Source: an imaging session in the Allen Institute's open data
# Burst cells, grey cells and a minutes-long memory in deep visual cortex

In this patch of deep visual cortex, most excitatory neurons barely react to pictures the mouse has seen for weeks. Only about three cells out of 149 fire detectably with each repeated flash. Against that quiet background, two small groups stand out. Thirteen cells, all on one side of the field, answer pictures with rare, very large bursts. Four others work in reverse: pictures suppress them, a blank screen releases them, and they go silent while the mouse drinks. Together these 17 cells produce about half of the summed calcium signal of detected firing in the task.

The circuit also carries more history than the task requires. The mouse only has to compare each picture with the one shown half a second earlier. Yet the response to a new picture depends on whether that picture was last seen seconds or minutes ago.

## The circuit and the experiment

The primary visual cortex receives signals from the eye through the thalamus, mainly in layer 4. Below that, layer 5 pyramidal neurons gather input from the whole depth of the cortex and send results to other cortical areas and to subcortical targets. This recording was made 375 micrometres below the surface, nominally upper layer 5, although the layer was not confirmed anatomically.

The excitatory neurons of one seven-month-old male mouse carried the calcium indicator GCaMP6f and were imaged 31 times a second. A "transient" here is a brightening at least five times a cell's noise. Such recordings miss most isolated spikes (Huang and colleagues, eLife, 2021), so a quiet cell need not be a silent one. The surrounding mesh of axons and dendrites, the neuropil, responded to every picture from about 65 ms after onset. Its glow made nearly every cell look responsive, so it has been subtracted from the cells' signals and is treated as a separate measure of local activity.

For an hour, one of eight natural pictures flashed for 250 ms, followed by 500 ms of grey. The picture repeated until it changed, and licking after a change earned water. On 164 occasions a flash was skipped. Five minutes of grey screen came before and after the task, and ten showings of a 30-second film ended the session.

The mouse had met these pictures in 27 earlier sessions. It caught 80% of 137 changes, typically licking after 0.4 s, but it also licked at 34% of comparable repeats. Early licks postponed the next change, so a picture typically stayed for 26 flashes and could then be absent for minutes. The mouse ran 86% of the time, braking almost to a halt about 18 times a minute.

## Thirteen cells answer in rare, large bursts

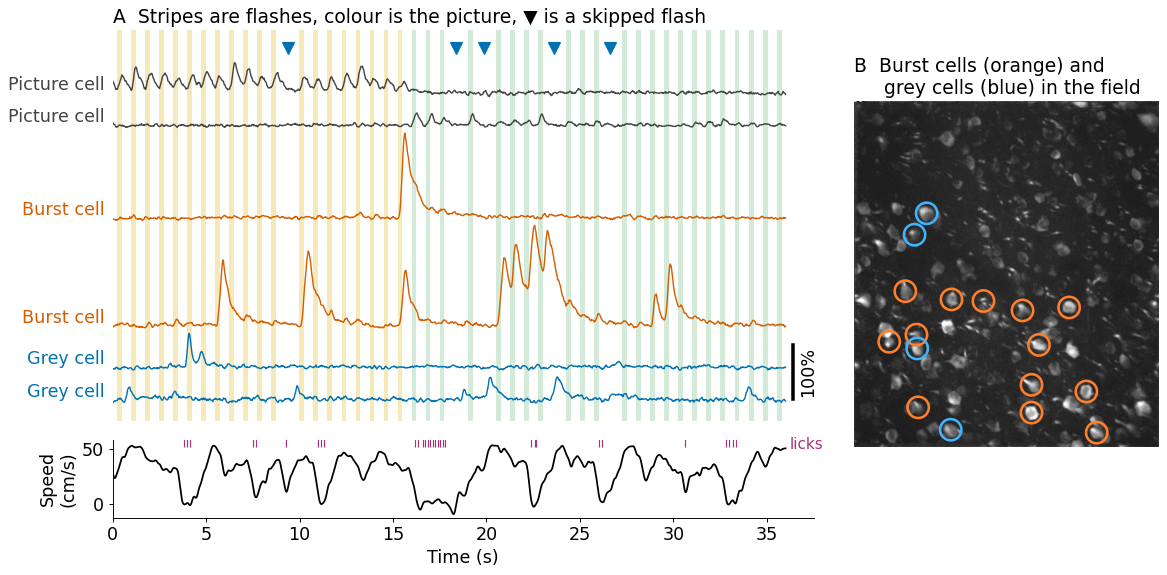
The figure shows 36 seconds chosen to illustrate three styles of activity. Ordinary picture cells give small responses to their preferred picture, seldom as reliably as the top one. In such cells a typical transient is a 16% brightening, and only about one in twenty exceeds 50%.

In 13 picture-driven cells, about a third or more of transients exceeded 50%, and these large events had a median size of 88%. They most likely reflect bursts of spikes, so I call these burst cells. They form the end of a continuum, and three of the grey cells described below came close to the same mark. The 13 were 9% of the population and produced 39% of its summed transient signal.

The bursts depended on vision. Each cell burst about 1.2 times a minute during the task, against 0.3 to 0.4 times on the grey screen, and skipping a flash cut bursting to about a quarter. Bursts began later than ordinary transients, at a median of 280 ms against 160 ms, but their timing was loose. The commonest onset was near 170 ms, and nearly half began while the picture was still on.

Burst cells were also fairly unselective: their best picture accounted for 29% of their activity, against 41% in other cells that followed the flashes. Two burst cells burst on the same flash about 1.6 times as often as chance predicted, which suggests some shared drive.

All 13 lay in one half of the field, which held half of the cells (p = 0.002, allowing for any dividing line). At rest they were about 25% brighter than their surroundings, whereas their typical neighbour was no brighter than its own.

Layer 5 pyramidal neurons in this area have active dendrites. Recordings and modelling indicate that input near the cell body, coinciding with input to the distant dendritic tuft, turns single spikes into bursts (Shai and colleagues, PLoS Computational Biology, 2015). That would fit a response that needs a picture, comes at a variable delay and usually fails. My guess is that the imaging plane slants into a deeper band of such cells.

Duller explanations remain open. Cells overloaded with indicator often have sluggish signals, but these events halved in 0.26 s, close to the 0.23 s of similar-sized events elsewhere. However, 14 of the 15 cells that stood out most brightly from their surroundings lay in that same half. Several burst cells also included the bright base of a dendrite, and two may be dendrites alone. Geometry and indicator level could therefore exaggerate both their size and their clustering.

## Each cell has its moment, and early cells are more selective

The median cell produced one transient a minute. Even so, 98 of the 149 cells distinguished among the pictures. In these cells the favourite picture accounted for a median 47% of activity on independent trials, where an even share would be 12.5%. They were selective but unreliable: the typical one gave a transient on only about 6% of flashes of its favourite. A handful exceeded a quarter of flashes, and one answered nearly all.

The cells' brightness still identified the picture on 73% of single repeated flashes, against 12% with shuffled labels. The neuropil did about as well, so leftover glow may contribute, but detected transients alone gave 60%. Picture identity is thus carried both by the few cells that visibly fire and by the tissue around them.

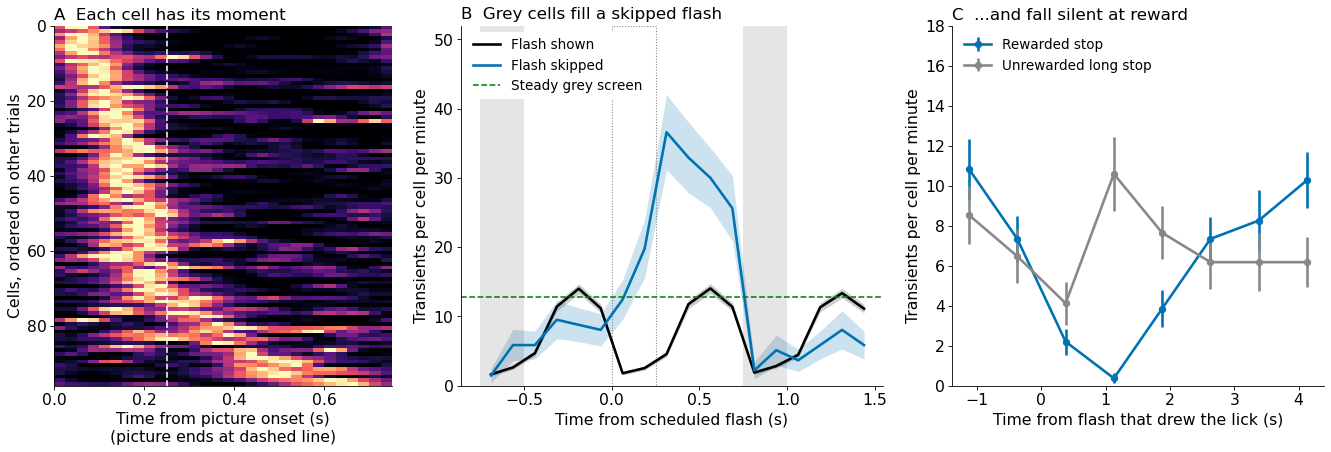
Cells had preferred moments in the flash cycle (panel A, where lighter means more firing). Of 96 that were both active enough to time and locked to the flashes, 71 most often began firing while the picture was on. Another 15 began in the 170 ms after it ended, and 10 began later in the grey interval. Each cell's preferred moment held across separate halves of the trials (rank correlation 0.77).

Among the cells driven by picture onset, earlier ones tended to be more selective. The 21 cells that typically began before 120 ms gave 65% of their activity to one picture. The 31 that began at 160 ms or later gave 31%.

A possible explanation is that a picture closely matching a cell's receptive field drives it over threshold quickly, while later cells rely on pooled, less specific input from other cortical neurons. The order is an average over many flashes and does not show that one cell drives the next. Differences smaller than about 30 ms are unresolved.

## Four cells prefer a blank screen

Four cells, here called grey cells, fired mainly between pictures (panel B). They averaged 2 transients a minute while a picture was on and 13 a minute at their peak late in the grey interval. One of them began no transient between 50 and 250 ms after picture onset in more than 4,000 repeated flashes.

When a flash was skipped, their rate climbed to 30 a minute, against 9 over the same interval after a normal flash. The next picture cut it to 4. Each cell fired on only 21 to 42% of skipped flashes, but at least one of the four fired on 70%. The rise occurred without licking and at both low and high running speeds. Two more cells showed a significant increase in transients, and 20 in all showed at least a slight brightening.

This looks like a signal that an expected picture is missing, but much of it needs no expectation. The same four were the most active cells during the long grey periods outside the task, where they produced 40% of all transients. Two of them almost stopped during the film, falling from 17 and 13 transients a minute to 0.6 and 1.6. In part, a skipped flash simply allows these cells to do what they do on any blank screen.

That is not the whole account, because their rate during a skipped flash was more than twice their steady rate on grey, 13 a minute. Rebound from inhibition could produce this overshoot, and so could a timing signal. This session cannot separate the two.

Electrical recordings in this task found that visual cortical firing ramps through a skipped flash, with no distinct response at the expected moment (Nitzan and Buzsáki, Science Advances, 2025). In the upper layers, suppression by familiar pictures and ramping during gaps are typical of VIP interneurons, which inhibit other inhibitory cells, while most excitatory cells show little activity in the gaps (Garrett and colleagues, eLife, 2020). Here a few deep, genetically labelled excitatory cells follow the VIP pattern. They may be released from inhibition when VIP cells are active, or they may share the same input.

## Grey cells fall silent during drinking

Between 0.75 and 1.5 s after a rewarded change, the four grey cells produced just two transients in 109 trials (panel C). That is 0.4 a minute, down from 9 before the change. They recovered by about three seconds.

The new picture does not explain this, since they fired 6.4 times a minute after missed changes. After 68 long unrewarded stops they fired 10.6 times a minute in the same window, while the rest of the population, burst cells aside, differed by only about a third between the two kinds of stop. However, those stops typically ended at 1.3 s, inside the window, whereas a drinking mouse stayed still until 2.5 s.

Stopping and licking account for much of the silence. With no water, standing fully still nearly halved the grey cells' rate, and rapid licking cut it to about a third. Drinking suppressed them further, but it also involved the heaviest licking, so reward itself cannot be singled out. A drop in arousal-related drive is a plausible cause, and the pupil did narrow then.

## The response to a change carries minutes of history

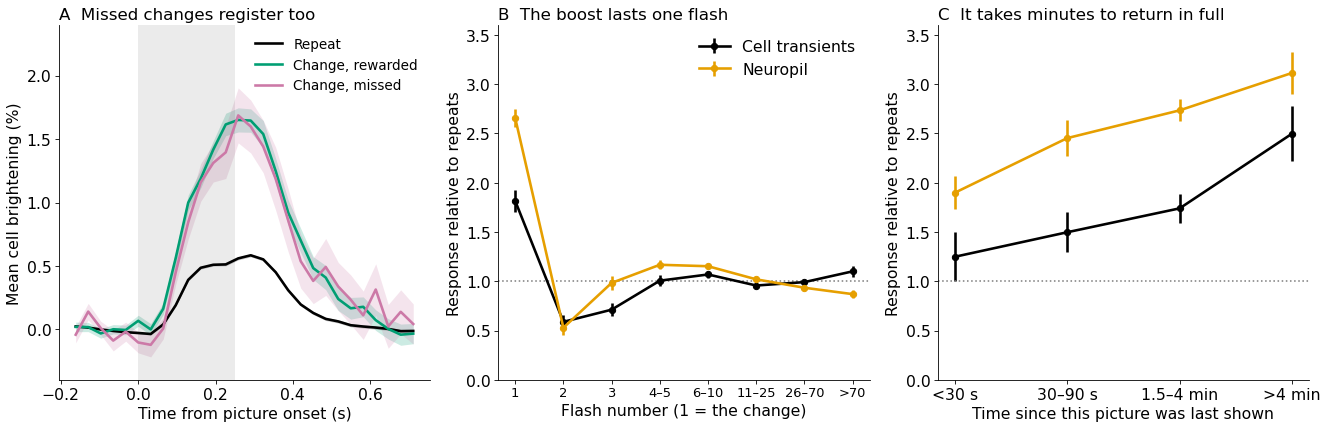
A changed picture evoked 1.8 times as many transients as the same picture did when repeated, and 2.7 times the neuropil response. In the neuropil the difference was clear by 130 ms, well before the typical lick.

This boost followed the stimulus more than the decision (panel A). Cells brightened by an average of 1.2% on caught changes and 1.1% on missed ones. Repeats that provoked a mistaken lick evoked no extra activity, at 2.0 transients against 2.2 without a lick and 4.0 for a true change. The impulsive licks therefore show no sign of starting as false change signals here. The misses are a weaker test, since 18 of the 28 were followed by a late lick, within 1.25 s.

The boost lasted one flash (panel B). The second flash fell to 0.6 of the usual response, a dip that went with drinking, since after misses the response was near normal. From about the fourth flash, transients held steady, even beyond 70 repeats, although the neuropil response slowly sagged by about a quarter.

Recovery was far slower (panel C). A picture returning within 30 seconds evoked 1.25 times its repeated response. The factor was 1.5 after 30 to 90 seconds, 1.7 after up to four minutes, and 2.5 after longer absences, with no plateau in sight. The neuropil followed the same course, from 1.9 to 3.1.

The relation survived allowance for the identity of both pictures, time in the session, pupil size and running speed (rank correlation 0.33 for cells and 0.48 for neuropil, 135 changes). It was absent from the flash just before the change, which argues against a general shift in excitability. How long the outgoing picture had been repeating made no difference.

Two results limit this finding. It was strong in the first half of the task but weak in the second, where only the neuropil still showed it significantly. Elapsed time also cannot be separated from the number of other pictures seen in between. The mouse itself was no more likely to catch a long-absent picture.

A model of this task explains change responses by synapses that weaken with use and recover with a time constant of 1.5 seconds (Hu and colleagues, PLoS Computational Biology, 2021). Such synapses would be fully rested within even the shortest absences here. The likeliest addition is a slower, picture-specific adaptation, arising locally or inherited from earlier stages. Separable forms lasting seconds and minutes are known in mouse visual cortex, although long familiarity suppressed the short-term ones (Chaloner and Cooke, Frontiers in Cellular Neuroscience, 2022). Here, weeks of familiarity have not erased the circuit's sensitivity to what it saw a few minutes ago.

## Brief stops pull the groups in different directions

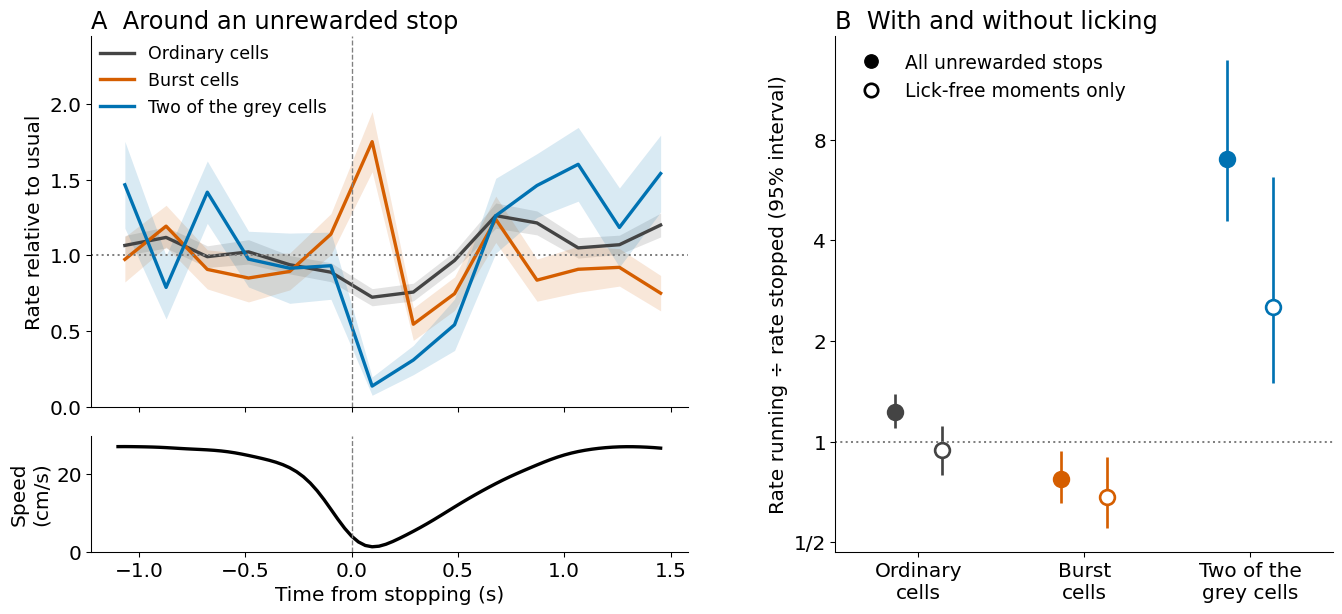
With picture, moment in the flash cycle and stage of the session matched, the population fired 1.36 times as often during running as during stops. These stops were not rest. Unrewarded ones typically lasted under 0.4 s, and 84% came with a lick.

Ordinary cells dipped by about a quarter as the mouse halted, then overshot by as much as it set off again (panel A). Away from rewards they fired 1.23 times as often during running, but in lick-free moments the ratio was 0.94 (panel B). Their apparent gain from running therefore cannot be separated from a dip around licking.

Two grey cells followed locomotion more closely. They fired seven to eight times as often during running, and still 2.5 times as often in lick-free moments. The other two changed little.

Burst cells went the other way. Eleven of the 13 fired less during running, and the group fell to 0.77 of its stopped rate, unlike the ordinary cells (p = 0.007). Their firing surged in the first 0.2 s of a stop, mostly through two cells. For the large bursts alone the running effect was not significant. Across the population, only six of 95 testable cells showed a significant effect individually, but cells' preferences agreed well between alternate minutes (rank correlation 0.65).

Running was not simply standing in for arousal. Unusually, this mouse had minutes-long episodes of wide pupil in which it ran more slowly (correlation −0.71). Activity was then about 23% higher at matched speed, but a cell's pupil effect did not predict its running effect (correlation 0.04).

In the upper and middle layers, running increases both excitatory responses and the activity of several kinds of inhibitory cell during visual stimulation (Pakan and colleagues, eLife, 2016). My guess is that braking and licking briefly shift that balance, differently for each group. The eye and the brain also moved slightly at stops, which could contribute to the smaller effects.

## The quiet cells wake up for a film

The sparse task response does not mean the cells were unable to respond. During the film the population averaged 2.8 transients per cell per minute, against 1.6 in the task and 1.9 in its last ten minutes. The 44 cells that were quietest in one half of the task data fired 0.3 times a minute in the other half, and 2.2 times a minute during the film. The pupil was wide then, but they had stayed quiet on the preceding grey screen with an equally wide pupil. Across all 149 cells, 74 fired at repeatable moments of the film.

The simplest explanation is that a moving scene offers many more features than eight still pictures, so more cells meet one that suits them. Long familiarity with the pictures may contribute, but the film also came last and carried no reward, so its advantage cannot be assigned to one cause.

All of this comes from one plane in one mouse, and the most distinctive groups contain only 13 and four cells. Within those limits, this patch of deep cortex carries several messages side by side. Early selective cells report which picture is present, the population response tends to be larger the longer that picture has been away, and grey cells mark the gaps. Whether the burst and grey cells are distinct anatomical types, with different targets in the brain, remains unknown.

